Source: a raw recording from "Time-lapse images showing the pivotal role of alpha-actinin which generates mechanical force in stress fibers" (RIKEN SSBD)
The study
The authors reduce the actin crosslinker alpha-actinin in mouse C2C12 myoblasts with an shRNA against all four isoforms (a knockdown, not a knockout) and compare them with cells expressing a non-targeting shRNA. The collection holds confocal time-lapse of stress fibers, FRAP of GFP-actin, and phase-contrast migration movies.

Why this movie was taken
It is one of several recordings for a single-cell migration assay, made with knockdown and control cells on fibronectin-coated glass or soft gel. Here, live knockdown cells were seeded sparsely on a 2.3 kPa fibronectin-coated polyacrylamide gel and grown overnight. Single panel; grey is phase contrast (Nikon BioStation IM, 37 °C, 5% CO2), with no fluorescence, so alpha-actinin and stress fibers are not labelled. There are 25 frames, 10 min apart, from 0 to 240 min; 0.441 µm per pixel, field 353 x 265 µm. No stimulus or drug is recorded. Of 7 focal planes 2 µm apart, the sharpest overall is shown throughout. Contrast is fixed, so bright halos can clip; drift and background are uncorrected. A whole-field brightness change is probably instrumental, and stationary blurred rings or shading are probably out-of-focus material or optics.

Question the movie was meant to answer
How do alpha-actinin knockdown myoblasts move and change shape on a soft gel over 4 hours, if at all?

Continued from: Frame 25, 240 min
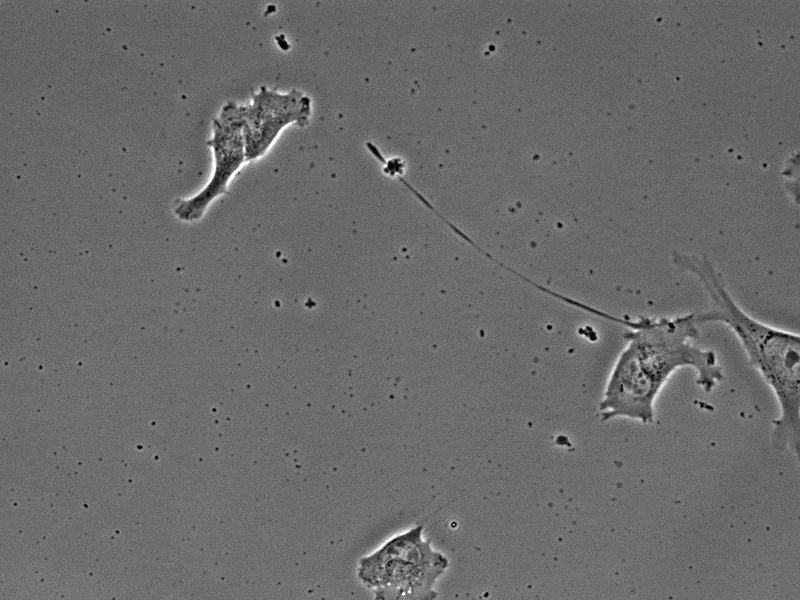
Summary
These myoblasts move by a contest among actin-driven protrusions, adhesions that anchor them to the gel, and contraction, probably by myosin II. A body moves when opposing pulls become unequal. In the first 30 min, lamellae formed, collapsed and refilled; the left-hand and star-shaped bodies barely moved, while the right-hand and spindle nuclei shifted about 25 and 15 µm. The right-hand cell then polarized, crawled about 65 µm between 40 and 70 min as its rear released, and left the field by 90 min. The other three mostly exchanged fronts. The left-hand cell's side arm lost its visible link by 90 min and the body shifted away; the fragment crept back, was rejoined by 160 min and lay against the cell by 170. The spindle cell moved about 17 µm after drawing in an arm, and its long process beaded and recoiled by 210 min.

The star-shaped cell rounded at 170 min and divided by 180-190 min; its daughters respread, separated by 210 min and crawled apart. The left-hand cell rounded by 200 min and divided by 220 min. Its daughters respread but remained together at 240 min.

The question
Partly answered. Knockdown myoblasts on this soft gel change shape continually, but travel varies widely. The right-hand cell shows fast, directed crawling (40-70 min), whereas the star-shaped cell's nucleus ended only about 25 µm from its start by 160 min despite repeated remodelling. The spindle cell's nucleus finished roughly 50 µm away, with reversals on the way. Long, slowly released processes are prominent (0, 40, 160 and 200 min). Division changes both shape and motion after 170 min. None of this is clearly special to the knockdown: in two control recordings from the same collection, one cell kept a beaded process up to about 200 µm long for four hours and its nucleus ended about 60 µm away, while the other exchanged arms, reversed and ended about 23 µm away. With so few cells, one lost from view, and no measure of remaining alpha-actinin, the movie cannot say which behaviours the knockdown causes.

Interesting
1. Processes kept through mitosis may guide division and respreading, as retraction fibers do in other cells [PMC7614879]. Both divisions ran roughly along retained processes, and three daughters refilled or followed them; the fourth had none visible. In a second knockdown recording a spindle-shaped cell also divided along its two retained processes and both daughters respread into them. Moderate confidence; whether controls do the same was not seen. Test: cut one process by laser or use micropatterned fibronectin, while imaging the spindle and integrins.

2. Processes thinned, parted and left material on the gel, at the left-hand cell's side arm (90 min) and probably its upper process (210 min). The side-arm fragment moved about 12 µm back toward the cell (100-150 min) and was rejoined, so either an unresolved strand persisted or the cell recaptured it. A role for alpha-actinin is speculative. Test: count breaks and recoveries in control, knockdown and rescued cells, with membrane, actin and paxillin labels, and with myosin inhibited.

3. New daughters may crawl more persistently than their mother: one older daughter moved about 55-60 µm from 200 to 240 min, but its sister only about half that, and the younger pair was followed for just 20 min after furrowing. Low confidence from two divisions. Test: track many lineages with cell-cycle reporters, midbody and cadherin labels; migration averages might need separating by time since division.

